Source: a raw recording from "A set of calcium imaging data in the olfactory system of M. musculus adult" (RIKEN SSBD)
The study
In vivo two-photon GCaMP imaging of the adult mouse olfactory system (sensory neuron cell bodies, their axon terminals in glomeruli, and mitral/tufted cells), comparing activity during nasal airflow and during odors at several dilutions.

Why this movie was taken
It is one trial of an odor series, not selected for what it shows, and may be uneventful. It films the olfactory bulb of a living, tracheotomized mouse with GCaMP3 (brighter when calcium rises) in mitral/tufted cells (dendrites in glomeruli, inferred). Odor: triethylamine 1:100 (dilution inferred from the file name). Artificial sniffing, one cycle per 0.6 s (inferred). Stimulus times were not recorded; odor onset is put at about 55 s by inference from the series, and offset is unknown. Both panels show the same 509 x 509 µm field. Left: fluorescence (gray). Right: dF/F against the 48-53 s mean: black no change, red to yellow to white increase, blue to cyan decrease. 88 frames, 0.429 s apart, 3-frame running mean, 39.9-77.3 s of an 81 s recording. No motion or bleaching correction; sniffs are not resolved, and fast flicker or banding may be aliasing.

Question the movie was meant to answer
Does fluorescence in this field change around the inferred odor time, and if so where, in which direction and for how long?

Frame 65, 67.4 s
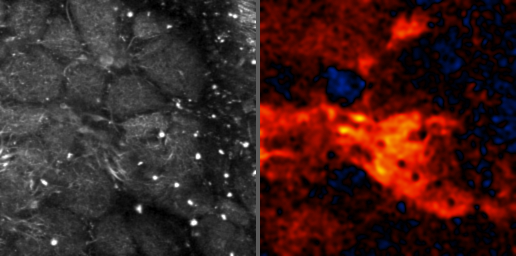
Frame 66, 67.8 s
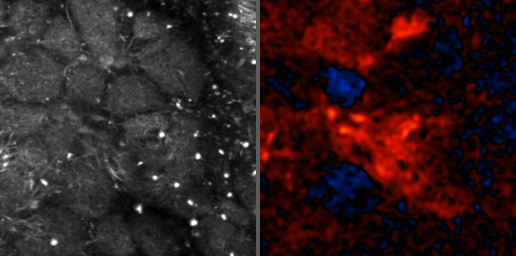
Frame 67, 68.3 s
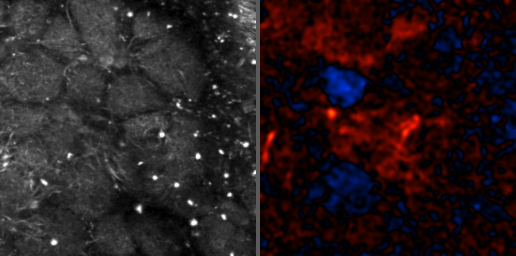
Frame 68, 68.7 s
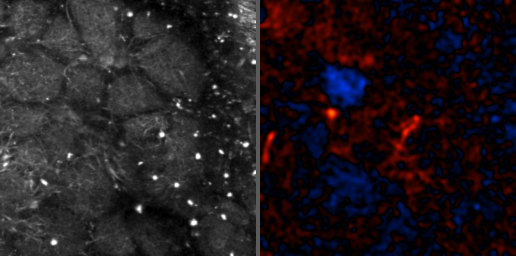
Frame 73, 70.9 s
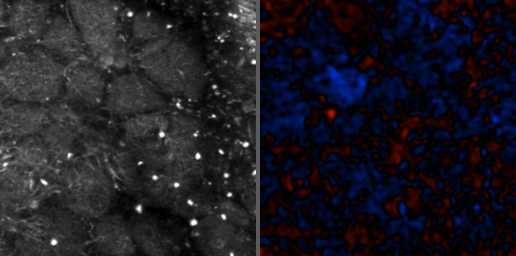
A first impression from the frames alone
A single small body stays active for several seconds after the odor response collapses, right beside the suppressed glomerulus. The body stands out at 67.8 s and gains slightly to 68.7 s as surrounding tufts empty. It remains visible through 73 s, nearly the whole dip of the adjacent glomerulus. Passive clearance should not produce a gain. During the plateau it looks connected to one elongated structure, yet that fades sharply while the body does not, so they are separate cells or calcium is compartmentalised. An inhibitory juxtaglomerular cell that keeps firing could cause the neighbouring dip, but GCaMP in this line is inferred to be in mitral/tufted cells. An excitatory tufted cell driving interneurons, or coincidence, is as likely.

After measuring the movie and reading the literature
Small bulb structure stays lit after odor ends
In a mouse's smell centre, one tiny spot lost its odor-evoked calcium glow about 2.6 seconds later than its surroundings in both of two trials, but whether it still fires or dims its neighbour is untested.

First, what could not be tested: there is no fill, z-stack, ablation, electrical record or clean-air movie, so cell type, continued firing and any effect on the neighbouring glomerulus are unproven. Two trials cannot relate persistence to dip duration.

What is seen is one small body whose calcium outlasts the odor response in 2 of 2 trials. Here it reaches half its late-odor level at 70.4 s, against 67.8 s for the ring around it; in Triethylamine_7 the times are 71.3 and 68.7 s. Among compact clusters, it is the only one delayed by at least 2.1 s in both trials, but 3 pass at 1.7 s and 7 at 1.2 s. In trial 7, 3.4% of responding pixels are later still. It is the most repeatable slow spot, not the only one.

The display averages three frames, which can round the offset over about 1.3 s and affects body and surround alike; it cannot create a 2.6 s difference between them. The undivided signal shows the same course, static puncta stay within about 2% here, and the field moves by at most 0.1 px. The movie was chosen after the spot was noticed, so trial 7 is the fairer test, and it passes.

The gain that was said to exclude passive clearance appears in 1 of 2 trials: +0.10 here, -0.011 in trial 7. Trial 7 decays almost exponentially, at 2.2-3.2 s. The low-pass test was inconclusive. Slow clearance and brief continued firing both remain open. A left-edge process also brightens at offset, strongly here and weakly in trial 7.

The link to the dip is weak but not empty. After the odor, body and adjacent glomerulus are anticorrelated slightly more than any remote dip patch: -0.83 against -0.78 at most among 15 here, and -0.94 against -0.93 among 31 in trial 7. This went against my reading, and I raise causation from 5% to 8%. Against it, any two signals relaxing after one stimulus anticorrelate, there is no correlation before the odor, and dips occur far away. My earlier statement that the glomerulus was already below baseline during odor holds for trial 7 (-0.12); here, -0.04 is no larger than the baseline SD.

The closest paper opened, PMC4219419, already reports slow and heterogeneous decays in glomerular-layer interneurons; PMC3578271 reports OFF cells beside glomeruli. The source paper was not found. What remains is one repeatable example of a known kind, of modest interest.

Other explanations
(1) Firing after odor end (OFF burst or persistent), about 40%, overlapping with the main account. For: shoulder in 1 of 2 trials; a left-edge process rises at offset, 0.18 to 0.60 here, more weakly in trial 7, 0.43 to 0.64. Against: no gain in trial 7. Untested: no electrical or faster recording. (2) The body, as an inhibitory cell, causes the adjacent dip, about 8%. For: in frames 69-88 body and adjacent glomerulus are more strongly anticorrelated than every remote dip patch, -0.83 (15 patches, strongest -0.78) here and -0.94 (31 patches, strongest -0.93) in trial 7; the times overlap closely. Against: the margins are small, the adjacent region is averaged over a larger area, and two signals relaxing after one stimulus anticorrelate anyway; no correlation before odor (-0.09 and 0.08); dips occur about 160 µm away here and across trial 7; in trial 7 the glomerulus is already at -0.12 during the odor. (3) Artefact of motion or display, under 5%. Against: a check shifts, a check puncta and undivided signal, same pixel twice; slow axial motion is only excluded indirectly. (4) Separate cells or compartments of one: undecidable; in trial 7 the body lies on an S-shaped path to the lower elongated structure.

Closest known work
Nearest: PMC4219419 (opened), two-photon GCaMP imaging with 1 s and 15 s odors. Same: slower, highly heterogeneous calcium decays in glomerular-layer interneurons, fast homogeneous ones in tufted cells; differing time courses in nearby interneurons; occasional off responses in mitral cells, none in almost 1000 tufted pairs. Differs: cell types set by virus; the passages read do not describe a slow body beside an undershooting glomerulus. PMC3578271 (opened): ON, OFF and inhibited juxtaglomerular neurons near the glomerular border; differs in being OFF onset rather than a prolonged ON response. PMC6597857 (opened): cells of one glomerulus differ in duration, and some mitral responses outlast sensory input; single inhalations, GCaMP6f. Not opened: PMC11908152, PMC8275716. Left as new: only this one repeatable example and its position beside a dipping glomerulus.

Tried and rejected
Low-pass of ring, elongated structures or upper process as drive: tau at the search limit (5.9 s), inconclusive. Ring subtraction made the body climb from 0.3 to 0.73, rejected because the body need not carry the full surround signal. Recovery fits of the dip gave 9.3 ± 6.4 and 8.8 ± 3.8 s, too loose to compare with the body. The spontaneous spot at (84,57) gives no clean decay. The spot at (62,98) falls later than the body here (70.9 s) but not in trial 7 (68.7 s). Persistence against dip duration needs more than two trials. Colour decoding underestimates dF/F, so gray values were used for amplitudes.

